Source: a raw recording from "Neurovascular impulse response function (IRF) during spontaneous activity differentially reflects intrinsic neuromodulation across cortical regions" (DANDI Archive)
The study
The authors use widefield imaging of dorsal cortex in awake, head-fixed mice to ask how spontaneous neuronal activity relates to haemodynamics, and whether neuromodulators and arousal matter for that relation.

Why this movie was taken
It is one resting-state recording of many, not chosen for its content; no stimulus or drug. Female Thy1-jRGECO1a mouse with a cannula; window over one hemisphere, anterior up (may be rotated or mirrored). Three panels of the same field: left, population neuronal calcium (jRGECO1a); middle, norepinephrine (GRAB-NE); right, total haemoglobin (blood volume). Each shows change from the pixel's clip median, brighter is more: calcium -4.3 to +11.3% dF/F, GRAB -4.3 to +4.5% dF/F, haemoglobin -3.4 to +6.1 uM. Single cells are not resolved. 54 s, 181 frames, 0.3 s apart; in the middle and right panels every second frame is interpolated. Fluorescence was corrected for haemoglobin absorption, but vessel artefacts can remain; no motion or bleaching correction was added. Light smoothing; no spatial scale. Separately recorded: body movement was highest at 18-20 s and 34-38 s; pupil diameter peaked at about 18-22 s and 36-38 s.

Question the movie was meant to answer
How do calcium, norepinephrine and blood volume vary over the cortex at rest, and how do they relate to each other and to arousal?

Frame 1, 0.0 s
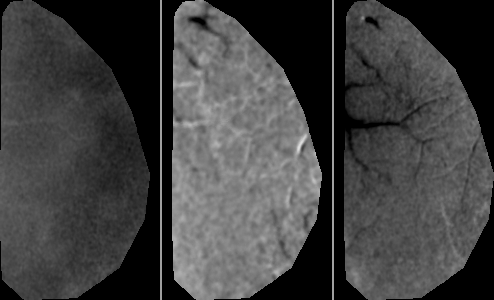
The system is one hemisphere of dorsal cortex in an awake mouse, where neurons, ascending noradrenergic axons and blood vessels continually influence one another. Thy1-driven jRGECO1a reports pooled calcium, mainly from excitatory neurons and their processes. GRAB-NE reports extracellular norepinephrine, which reaches cortex chiefly from widely branching locus coeruleus axons. Total haemoglobin reports blood volume. From other work, local activity dilates arterioles within about a second or two, while norepinephrine, rising with arousal, can constrict vessels and change neuronal excitability. With no stimulus, the recording asks how far blood volume follows neurons and how far it follows arousal.

The cortex begins in a quiet state, before the recorded bouts of movement and pupil dilation. Calcium is near its median over the presumed medial cortex and slightly below it laterally, with no strong active patch. GRAB-NE is near or modestly above its median, most evenly in posterior cortex; the sharp lines along vessels are probably residual haemoglobin or motion artefact rather than local release. Blood volume is near its median in posterior tissue but about 1 uM below it in medial-central cortex, and a branching surface tree from the presumed midline holds less haemoglobin than its own median, consistent with narrower or less filled vessels. Whether it is arterial or venous cannot be told here.

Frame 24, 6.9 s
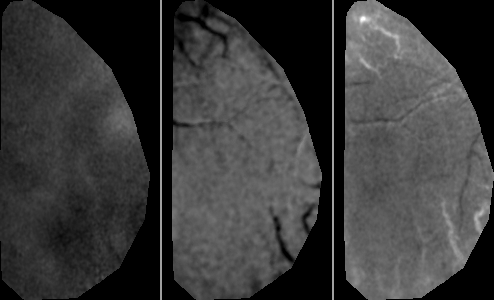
The cortex stays at rest but is not silent: local excitatory populations take turns being active and quiet. Raised calcium appears in central cortex at 1.2 s, in a posterior-central patch at 2.7–3.0 s and in posterior cortex at 3.9 s. Between these moments posterior cortex drops into deep silence (1.8–2.1 and 3.3 s), and anterolateral cortex does so at 3.6 s. Activity then favours anterior-central cortex, rises over most of the field for one frame at 6.0 s, and ends as a weak lateral patch. These shifts fit spontaneous network activity with brief local down-states, probably carried by cortico-cortical and thalamic connections; no continuous travelling wave can be established.

GRAB-NE swings by about 2% everywhere at once, low at 0.6, 1.8–2.4, 3.6, 5.4 and 6.6 s and high at 1.2, 4.8 and 6.0 s. Release and clearance of norepinephrine would hardly reverse so often, and a smaller flicker of the same kind appears in another mouse carrying a sensor blind to norepinephrine. Movement or uncorrected blood absorption is the likelier source.

The midline tree refills towards its median, and anterior and posterolateral surface vessels gain blood. Blood volume does not copy each calcium patch, which suggests that vessels integrate activity over seconds or follow a shared systemic drive.

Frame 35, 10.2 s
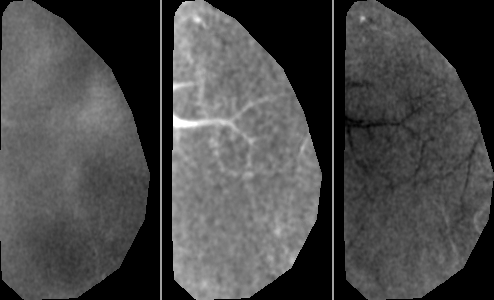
Excitatory populations keep trading activity, then anterior and medial cortex become active together. Calcium is raised in lateral-central patches at 8.4 s and in small posterior spots at 9.0 s, and subsides at 9.6–9.9 s as posterior cortex falls into a deep silence. By 10.2 s calcium has risen broadly, strongest anterolaterally and medially; posterior cortex climbs out of its silence but remains the weakest region. The patches do not follow vessels, which favours a neuronal origin, probably recurrent cortical and thalamic drive, though GRAB-NE jumps in the same frame and part of the field-wide step may be shared with it.

GRAB-NE and blood volume swing in opposite directions: GRAB-NE jumps up and haemoglobin drops at 9.0 s, both largely reverse by 9.6 s, then repeat at 10.2 s. Norepinephrine-driven constriction could produce this opposition, but such simultaneous reversals within 0.6 s are fast for vessel tone. GRAB-NE also traces the midline tree, so residual absorption or slight brain movement probably contributes; paired light and dark edges along that vessel around 8.1–8.4 s support movement. A norepinephrine pulse is therefore possible but unproven. Any blood-volume increase driven by the latest calcium rise would be expected only later.

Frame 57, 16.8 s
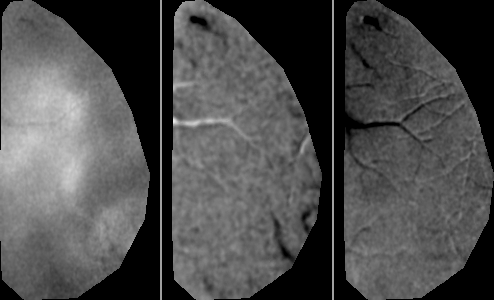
Excitatory populations in medial-central cortex move from small, alternating bouts into strong joint activity. Calcium subsides by 11.4 s, then a band appears toward posterolateral cortex (12.0–12.6 s), followed by posterior cortex (13.5 s) and central and posterior-medial cortex (14.7 s). A central territory becomes active from 15.3 s and rises steeply by 16.8 s, with a separate weaker posterolateral patch. This territory is probably sensorimotor. The surge precedes the recorded movement peak (18–20 s), so motor preparation, early movement or rising arousal could each drive it.

GRAB-NE gives no pulse ahead of the surge: it stays below its median, sinks to about 1.6% below at 15.6–16.2 s while blood volume rises, and has recovered part of the way by 16.8 s. Blood volume falls across the field by 16.8 s, and the anterior and posterolateral vessels, probably veins, empty sharply along with the midline tree. Arteriolar constriction is possible, but a pressure change acting on veins is likelier at this speed, and paired light and dark vessel edges, with an anterior vessel spot dark in both GRAB-NE and haemoglobin, point to brain displacement. Any dilation driven by the surge would come later.

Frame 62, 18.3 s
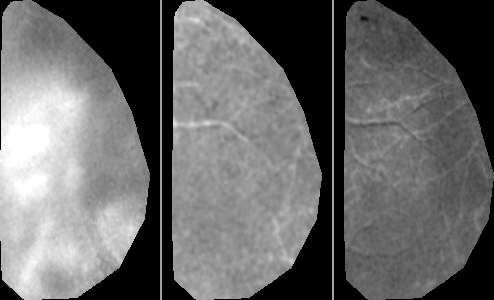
Excitatory populations across medial and posterior cortex are recruited into a near-global active state as the recorded movement bout begins and the pupil nears its peak. Calcium in the medial-central territory eases at 17.1–17.4 s, so this is a second surge rather than one steady climb. A small posterior patch appears at 17.4 s and grows into a strong arc by 18.0 s, and by 18.3 s two medial foci are the strongest. The anterior tip and lateral cortex lag. Motor commands, sensory feedback and arousal probably combine; the posterior arc may include visual cortex, which running and arousal activate in other work.

GRAB-NE climbs step by step through the interval, from 0.7% below its median at 16.8 s to above it by 18.0 s. Tissue blood volume does not fall over those samples, so absorption alone does not explain the climb. Norepinephrine released with rising arousal is plausible, following the first calcium surge rather than leading it.

The midline tree's haemoglobin jumps above median by 17.4 s, a reversal within 0.6 s that weakens the constriction reading of 16.8 s and favours brain movement. Medial-central tissue holds about 1 uM of extra blood at 17.4–18.0 s, hardly more than just before the surge, compatible with a vascular delay.

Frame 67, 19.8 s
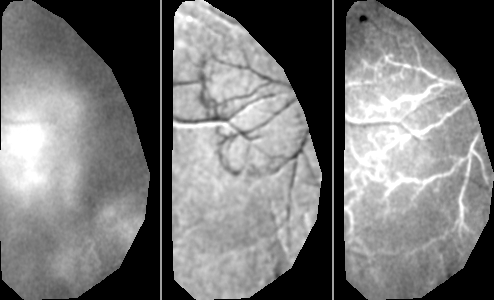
The arterial supply now dilates behind the neuronal surge. Medial-central excitatory populations peak at 18.6–18.9 s, fade by 19.5 s and partly re-ignite in a medial focus at 19.8 s, while posterior activity wanes. Haemoglobin climbs along tortuous branches that enter from the lateral edge and run medially, probably middle cerebral artery branches. Medial-central tissue fills at the same time and by the larger absolute amount, from about 0.7 uM above median at 18.6 s to 4.8 uM at 19.8 s. This climb, a second or so behind the calcium peak, fits neurovascular coupling. Lateral trunks outside the strongest calcium also fill, so dilation conducted upstream or an arousal-linked drive probably contributes.

The midline tree does not join in, which suggests it is venous, an identity left open at 0.0 s and further reason to doubt the constriction reading at 16.8 s.

GRAB-NE dips at 19.2 s but reaches nearly 2% above median by 19.8 s. Blood volume is rising steeply, so uncorrected absorption would push GRAB-NE down, as it does along the dark artery-shaped lines. The parenchymal rise is therefore plausibly norepinephrine, although paired midline edges show that movement remains. Net constriction is not visible here.

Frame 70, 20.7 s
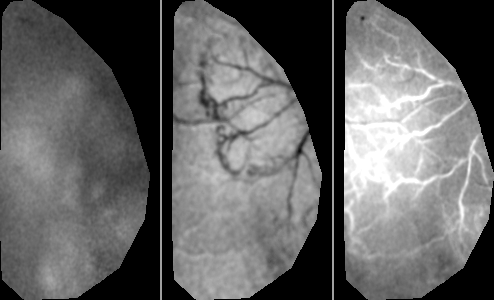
Medial-central excitatory populations fall out of their active state as the recorded movement peak ends, while the blood supply reaches its maximum. Calcium in the medial focus stays strong at 20.1 s, when a posterior patch briefly flares, then drops steeply at 20.4 s and by 20.7 s has lost nearly two thirds of its height. Waning motor and sensory drive is a likely cause; indicator decay means firing probably dropped a little earlier.

Blood volume in the medial-central territory levels off at about 5 uM above median near 20.4 s, some 1.5 s after the calcium peak, with the lateral arteries still widely filled. The filling is largest in the territory that carried the surge and stays high as its neurons quieten, which supports the neurovascular reading: dilation lags and outlasts activity. Posterior cortex, also active around 18 s, gains far less, so coupling is uneven or the posterior bout was too brief.

GRAB-NE eases after 19.8 s but stays above its median between the vessels, so norepinephrine may still be raised. Its dark branches match blood-filled arteries, and rising absorption could account for part of the fall. Constriction still does not appear.

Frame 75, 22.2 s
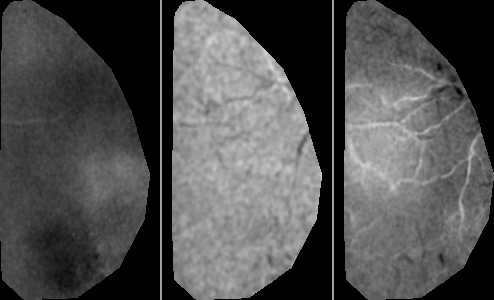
The vascular response to the surge now winds down. The medial-central territory loses much of its extra blood volume between 20.7 and 21.6 s, while the lateral feeding arteries stay visibly filled to 22.2 s. Arteriolar muscle is probably regaining tone as neuronal drive fades. Calcium peaked at 18.6–18.9 s and blood volume near 20.4 s, so the vessels trailed the neurons by about 1.5 s, consistent with neurovascular coupling.

Excitatory populations return to brief, shifting activity: a posterior patch at 21.0 s, a lateral one at 21.3 s, and posterior again at 21.6 s. By 22.2 s most cortex is below median, posterior cortex deeply so, while a lateral patch is active. Withdrawn drive or active inhibition could silence the posterior population.

GRAB-NE dips at 21.6 s and rebounds by 22.2 s. Haemoglobin was already falling, so this rebound did not start the decline; constriction from earlier release remains possible. The artery-shaped GRAB-NE shadows fade with haemoglobin, strengthening the absorption explanation for those lines.

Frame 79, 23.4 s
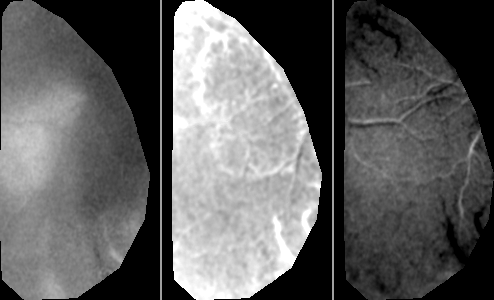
Medial-central excitatory populations re-enter a strong joint active state, this time outside the recorded movement peaks, although the pupil is still wider than its usual size. The lateral bout fades by 22.8 s and posterior cortex recovers from its silence. Calcium then jumps across medial-central cortex between 23.1 and 23.4 s while lateral cortex stays low. Its smooth, regional shape favours synchronized recurrent or thalamocortical drive in a brain that has not yet settled from the earlier arousal.

Blood volume falls by 22.8 s while GRAB-NE also dips, so a norepinephrine rise did not start this decline. By 23.4 s GRAB-NE is nearly 3% above median across the field, its highest so far, while tissue haemoglobin has dropped only slightly further. Absorption by blood is thus too small a change to explain the broad rise; norepinephrine release or a movement effect is likelier, and so fast a step argues against reading all of it as release. Anterior and posterolateral vessels, probably veins, do lose much blood and shine in GRAB-NE, as reduced absorption predicts there; a pressure change or brain displacement could empty them. Surge-driven dilation would come later.

The midline trunk shows paired light and dark edges rather than filling, so its brightness here is displacement and its probable venous identity stands.

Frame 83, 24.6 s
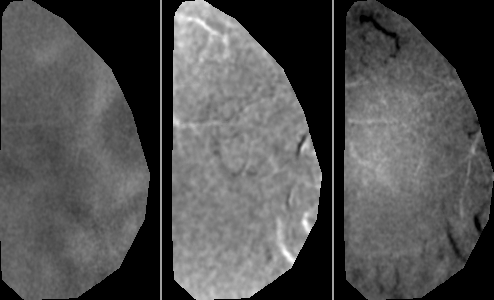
Excitatory populations end their joint active state in sequence: activity spreads outward from medial-central cortex, then collapses there first. By 23.7–24.0 s calcium has evened out across medial cortex, while posterior and posterolateral patches strengthen. Medial-central calcium drops abruptly by 24.3 s, leaving two posterior patches that largely fade by 24.6 s, with weak lateral activity remaining. Spread through cortico-cortical or thalamic connections, followed by synchronous loss of excitation or strong inhibition, is a plausible cause.

Medial-central tissue meanwhile gains blood from about 24.0 s, visibly continuing after its neurons quieten. This again supports neurovascular coupling, with the lag here nearer one second. Anterior and posterolateral vessels remain depleted, so the response is not uniform.

GRAB-NE falls broadly while blood volume recovers. Norepinephrine may be clearing, but such a fast fall also fits absorption or movement. The midline trunk flips from dark to light in GRAB-NE at 24.6 s while still holding extra haemoglobin, so simple absorption cannot explain that line.

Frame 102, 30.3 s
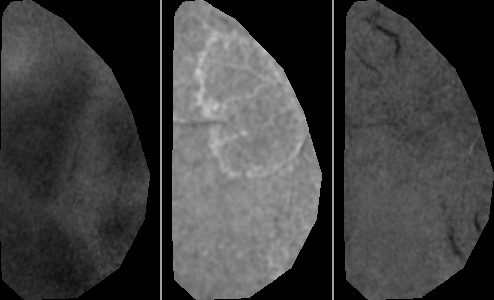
Excitatory populations leave the shared surges for shifting local activity, now outside the recorded movement peaks, and the strongest event is lateral. After a medial-central lull at 25.5 s, calcium rises anteromedially and in a lateral-central patch (26.4 s), forms a diagonal band toward posterolateral cortex (27.6 s), then favours posterior cortex (28.5 s). At 29.1 s a lateral patch flares to about 8% above median, with a smaller anteromedial focus, and is gone 0.3 s later. Lateral cortex then falls into deep silence by 30.0 s, as if the burst recruited inhibition or left the local network depressed. By 30.3 s most cortex is below median, with a modest anteromedial patch.

GRAB-NE dips at 27.6 s but otherwise stays about 1–2% above median from 25.2 to 28.8 s, and returns to median by 29.4 s. Blood volume is mostly below its median over the same seconds, lowest at 26.4 s. Lingering norepinephrine with mild constriction would fit, but paired edges along the midline trunk indicate displacement, which may also explain its contrast flip at 24.6 s.

The anterior and posterolateral vessels partly refill by 29.4–30.3 s, while their bright GRAB-NE outlines fade, supporting absorption. The scalloped GRAB-NE outlines partly retrace, with reversed contrast, the artery shadows of about 20 s, so they are a vessel effect rather than local release.

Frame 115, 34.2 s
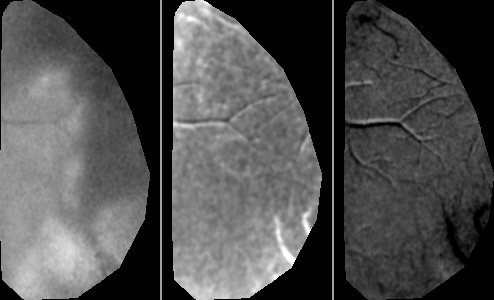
Excitatory populations jump from near silence into a joint medial and posterior active state as the second recorded movement bout begins. A brief medial and posterior bout (30.9–31.5 s) fades by 32.4 s. Calcium then falls low, especially posteriorly at 33.0 s, and only a lateral patch is active at 33.6 s. By 34.2 s nearly all medial cortex is active, strongest in a posterior, possibly visual, patch, while anterior and lateral cortex lag. Motor and arousal drive probably recruit these areas together, as at 18.3 s.

GRAB-NE rises at 32.4 s, eases, and rises again at 33.6 s, before the surge, each time by about 1%. Swings of this size have recurred throughout the quiet periods, so norepinephrine released ahead of movement is possible but not shown.

By 34.2 s haemoglobin drops and the posterolateral vessels, probably veins, empty strongly. In other awake mice, large draining veins lose haemoglobin at locomotion onset, before cortical blood volume rises (PMC11931294), so a pressure change or venous narrowing is a good candidate; paired edges along the midline tree show that brain displacement adds to it. Surge-driven dilation is not yet visible.

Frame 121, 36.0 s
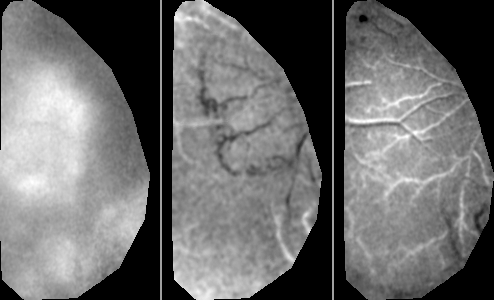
Excitatory populations sustain the surge and shift its centre to medial-central cortex as recorded movement and arousal approach their second peak. The posterior patch weakens by 34.8–35.1 s while medial-central calcium strengthens, then posterior and posterolateral cortex recover by 35.4–36.0 s, so all three territories are active together. A small medial focus flares at 35.7 s, and by 36.0 s the medial-central territory is broadly and strongly active, probably through combined motor, sensory and arousal drive.

Arteries now dilate. Medial-central tissue is already above its median at 34.8 s, and by 35.4 s it and the fine arterial branches over it have filled, before the lateral trunks, which brighten by 36.0 s. This order supports dilation starting in active tissue and being conducted upstream, as suggested at 19.8 s; retrograde dilation of pial arteries is known from other awake mice (PMC7481125). Posterior branches fill by 35.4 s and already ease by 36.0 s.

GRAB-NE shows no broad surge matching calcium, staying within about 0.6% of its median; added blood could mask a small rise. Its dark vessel tree only partly matches filled arteries, so absorption and movement may both contribute. Any norepinephrine-driven constriction is not preventing this dilation.

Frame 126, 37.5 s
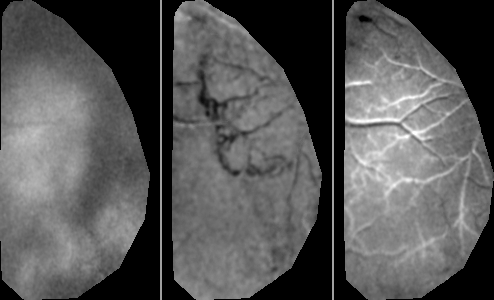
The medial-central surge breaks up and weakens while its blood supply keeps growing, with recorded movement and pupil dilation still near their second peak. Excitatory activity fragments into medial and lateral foci at 36.3 s, favours a more posterior medial focus at 36.6 s, rebounds with a posterior patch at 37.2 s, and fades by 37.5 s. A posterolateral patch persists throughout. Recurrent circuits probably re-ignite locally while sensory and motor drive continues.

Haemoglobin dips slightly around 36.6 s, then arteries and medial-central tissue fill strongly by 37.2–37.5 s. This is again one to two seconds behind the calcium peak near 36.0 s, though arousal could contribute. Posterior branches fill again, and the posterolateral vessels, probably veins, lose their deficit by 37.5 s, perhaps through increased outflow or recovered pressure.

GRAB-NE is raised at the anterior and posterior margins until 36.6 s, then falls as blood volume rises. Norepinephrine could be easing, or absorption masking it; paired midline edges indicate movement.

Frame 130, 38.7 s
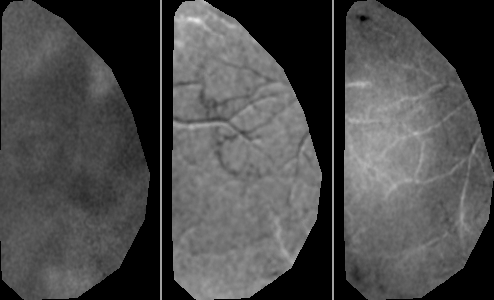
Medial-central excitatory populations now drop out of their active state as the recorded movement peak ends. Calcium weakens through 38.1 s, leaving a medial focus and a more lateral strip, then collapses across the territory by 38.4 s. By 38.7 s most cortex is near or slightly below median, with only weak posterior and small anterolateral patches. Such a broad, steep fall suggests synchronized withdrawal of motor and arousal drive, perhaps helped by inhibition.

The blood supply is easing but outlasts the neurons. Arterial branches over medial cortex have lost some of their extra blood by 38.4 s and posterior tissue about half of its extra blood, while lateral trunks still stand out and medial-central tissue keeps about 2.5 uM above median. The medial arterioles are probably regaining tone first, with downstream microvessels draining behind them.

GRAB-NE dips at 37.8 s, about 0.9% below median, then returns to median by 38.7 s, after medial arterial blood begins falling. Norepinephrine could hasten constriction, but did not clearly start it. Reduced absorption and movement, shown by paired midline edges, could contribute.

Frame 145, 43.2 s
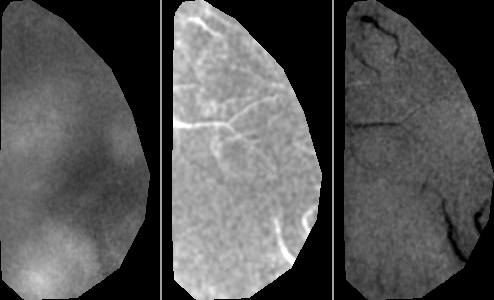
Excitatory populations spend several seconds mostly depressed, broken by sharp lateral flares, then re-enter joint activity without a recorded movement peak. Medial-central calcium sinks by 40.2 s while anterior cortex and a lateral strip are modestly active. At 40.5 s an anterolateral patch flares to about 6% above median, alongside an anterior focus, and is over within 0.3 s, leaving nearly all cortex low by 41.1–42.0 s. A second lateral patch fires at 42.3 s and fades as posterior cortex recovers. By 43.2 s posterior, possibly visual, cortex is strongest and medial-central cortex has joined, probably through recurrent or thalamocortical drive.

Medial-central tissue loses its extra blood by about 40.5 s, completing the vascular recovery as neuronal drive stays low; the lateral flares bring no visible filling.

GRAB-NE rises broadly between 42.6 and 43.2 s, while tissue blood volume, already low, falls no further. Norepinephrine release alongside the surge is plausible, though one jump between two samples is weak evidence. Posterolateral and anterior vessels, probably veins, empty sharply, as around the 23.4 and 34.2 s surges, and their bright GRAB-NE outlines fit reduced absorption. The midline trunk darkens in all three signals at 42.6 s, then flips in GRAB-NE alone, favouring displacement. Surge-driven dilation is not yet visible.

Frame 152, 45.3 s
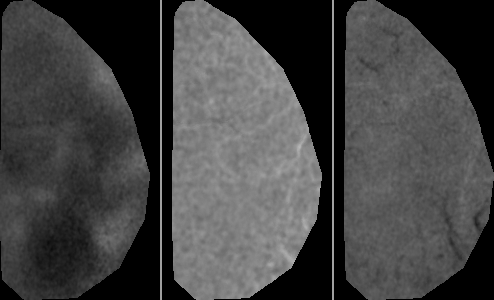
Excitatory populations end this surge within a second, and activity shifts to lateral cortex. Medial-central and posterior calcium stay high at 43.5 s, then collapse together by 43.8 s as a lateral patch appears. This patch grows into a strong lateral band at 44.4 s and fades by 44.7 s, leaving a weaker posterolateral patch. By 45.3 s most cortex is below median, posterior cortex most deeply, probably through withdrawn recurrent drive or inhibition.

Blood volume rises broadly by 43.8 s but is subsiding by 44.4 s, except modestly in posterior and medial tissue. A short dilation is possible, but the sustained filling seen after the movement-linked surges is missing, so surge duration or arousal probably shapes the response.

GRAB-NE drops sharply by 43.8 s, climbs until 45.0 s and eases again, largely opposite to haemoglobin. GRAB-NE sensors usually switch off over about a second, so this drop weakens my norepinephrine reading at 43.2 s and favours absorption or movement.

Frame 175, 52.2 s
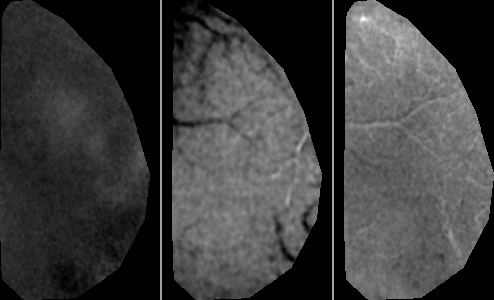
Excitatory populations return to local, shifting activity, again without a recorded movement peak. After a broad medial low (46.5 s), a lateral patch fires at 47.1–47.4 s while posterior cortex is deeply quiet, then calcium rises anterolaterally (47.7 s), in medial-central cortex (48.9 s), in a small medial focus (49.5 s) and in a strong lateral patch (50.7–51.0 s). By 52.2 s most cortex is below median, probably because recurrent drive has waned.

GRAB-NE peaks at 48.0 s, when blood volume is low, and has lost most of that rise by 48.6 s as blood volume recovers, so this episode is again opposed and does not isolate norepinephrine. The later fall is more telling: GRAB-NE drops from above to below median between 50.4 and 51.0 s with blood volume unchanged, stays low, and blood volume rises afterwards.

By 52.2 s blood volume is up broadly, most anteriorly, while calcium is low. The 51.0 s lateral patch poorly matches that distribution, so released constriction as norepinephrine falls, or a systemic pressure change, is likelier than local coupling. Anterior, midline and posterolateral vessels refill and darken in GRAB-NE, supporting absorption there; at 51.0 s the midline trunk is dark in both signals, which fits displacement better.

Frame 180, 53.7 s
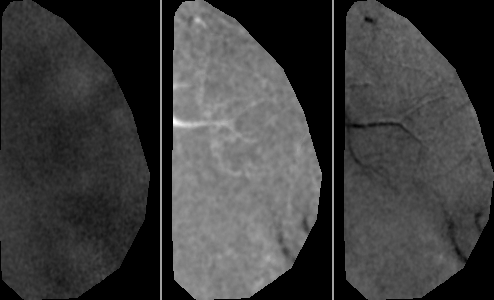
Excitatory populations stay in weak, local rotation, with no joint surge or recorded movement peak. Calcium rises anterolaterally at 52.5 s, then in anterior-central and lateral patches at 52.8 s while posterior cortex is deeply low. The patches fade as posterior cortex recovers, and most cortex is below median by 53.7 s, probably because recurrent drive is too weak to recruit a shared state.

GRAB-NE falls to about 1.6% below median at 52.8 s and climbs back to median by 53.4 s, while tissue blood volume hardly changes. Absorption does not explain that climb, but its speed is that of the field-wide swings seen all through the quiet periods, so it is weak evidence for norepinephrine release. The haemoglobin drop displayed at 53.7 s lies on an interpolated frame and gives no independent timing, so it cannot show constriction following the GRAB-NE rise.

At 53.4 s the anterior and posterolateral vessels still hold extra blood and are dark in GRAB-NE, as absorption predicts.

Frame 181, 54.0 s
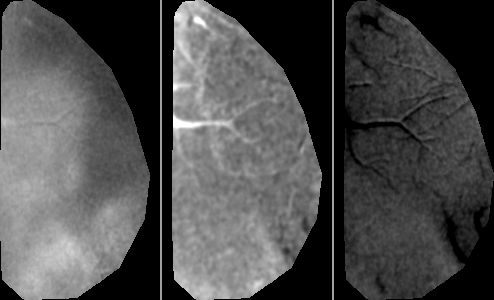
Excitatory populations end their quiet rotation with a joint surge. Within 0.3 s calcium rises from below median across medial-central and posterior cortex, most strongly in a posterior, possibly visual, patch and more weakly posterolaterally, while anterior and lateral cortex lag. This resembles the 34.2 and 43.2 s onsets. With no recorded movement peak, recurrent or thalamocortical drive is likely, though a small arousal remains possible.

Haemoglobin is nearly 2 uM lower across the field than in the last measured sample, at 53.4 s, and the posterolateral and anterior vessels, probably veins, empty sharply, as at earlier surges. Constriction or a pressure change could contribute, but paired light and dark edges along the midline tree's branches indicate displacement. Any surge-driven dilation would fall after the recording ends.

GRAB-NE eases over central-lateral tissue and brightens at the anterior-medial and posterior margins, so no broad norepinephrine pulse accompanies the surge. The emptied posterolateral vessels stay dark in GRAB-NE, unlike at earlier surges, so absorption alone does not explain vessel contrast there.

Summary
Excitatory neurons in this cortex alternate between rotating local activity and brief joint surges, and the blood supply follows the stronger surges with a delay. At rest, calcium patches shift between medial, posterior and lateral cortex (0–15 s, 25–33 s, 45–53.7 s), with deep local silences and sharp lateral flares lasting a few tenths of a second (29.1, 40.5 s). Joint surges come at 16.8–20.1 s and 34.2–38.1 s, around recorded movement and pupil dilation, and at about 23.4, 43.2 and 54.0 s without a movement peak. Motor, sensory and arousal drive probably support the first pair; recurrent or thalamocortical drive may start the others.

After the movement-linked surges, arteries and medial-central tissue fill with blood, peaking about 1.5 s and 1.2 s behind the calcium peaks (18.9 to 20.4 s, 36.0 to 37.2 s). Blood volume outlasts the activity before draining by about 23 and 40 s. This fits neurovascular coupling. GRAB-NE flickers across the whole field by 1–2%, largely from movement or absorption. Beneath that it has one slow change: it averages about 0.9% below median before the first bout, 1.1% above it at 18.6–28.8 s, and near median afterwards.

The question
The movie answers this partly. Calcium varies regionally and fast, blood volume more slowly and along arteries, and GRAB-NE mostly as a broad field. A delayed copy of medial-central calcium accounts for nearly four fifths of the variation in blood volume there. The relation is weaker elsewhere: posterior cortex gains little blood after 18 s, and blood rises at 52.2 s while calcium is low. The slow GRAB-NE rise starts while blood volume is climbing, which uncorrected absorption would oppose, so norepinephrine release with the first bout is plausible. It is not proven: a sensor blind to norepinephrine, in another mouse, also rose by nearly 2% for some seconds near a pupil peak, and no comparable rise accompanies the second bout here. Blood volume was mostly below median in the later part of the rise (25–29 s), as mild constriction would predict. Movement and arousal accompany the strongest surges, but two bouts cannot separate arousal from neuronal activity.

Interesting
1. The surges outside movement peaks produced smaller blood responses (24.0–24.6 s, 43.8–44.4 s), but their calcium was also smaller and much shorter, and one fixed delayed response predicts the small size. Extra dilation from arousal is therefore not needed to explain the difference, though it is not excluded. Optogenetic activation of matched duration at different pupil sizes would test it.

2. Posterolateral and anterior vessels, probably veins, lost blood at surge onsets (16.8, 23.4, 34.2, 43.2, 54.0 s). In other awake mice, large draining veins lose haemoglobin at locomotion onset, before cortical blood volume rises (PMC11931294). Small body movements may raise pressure and displace the brain as cortex activates. I am fairly sure of the coincidence, unsure of the mechanism. Motion-corrected vessel-diameter imaging with muscle and respiration recording would help.

3. The 34.2, 43.2 and 54.0 s surges were strongest first in posterior, possibly visual, cortex, and in the second movement bout medial-central cortex led from 34.8 s. A preferred recruitment route is possible but speculative; the 16.8 and 23.4 s surges began medially. Onset maps over many recordings, in darkness and with posterior silencing, would test it.

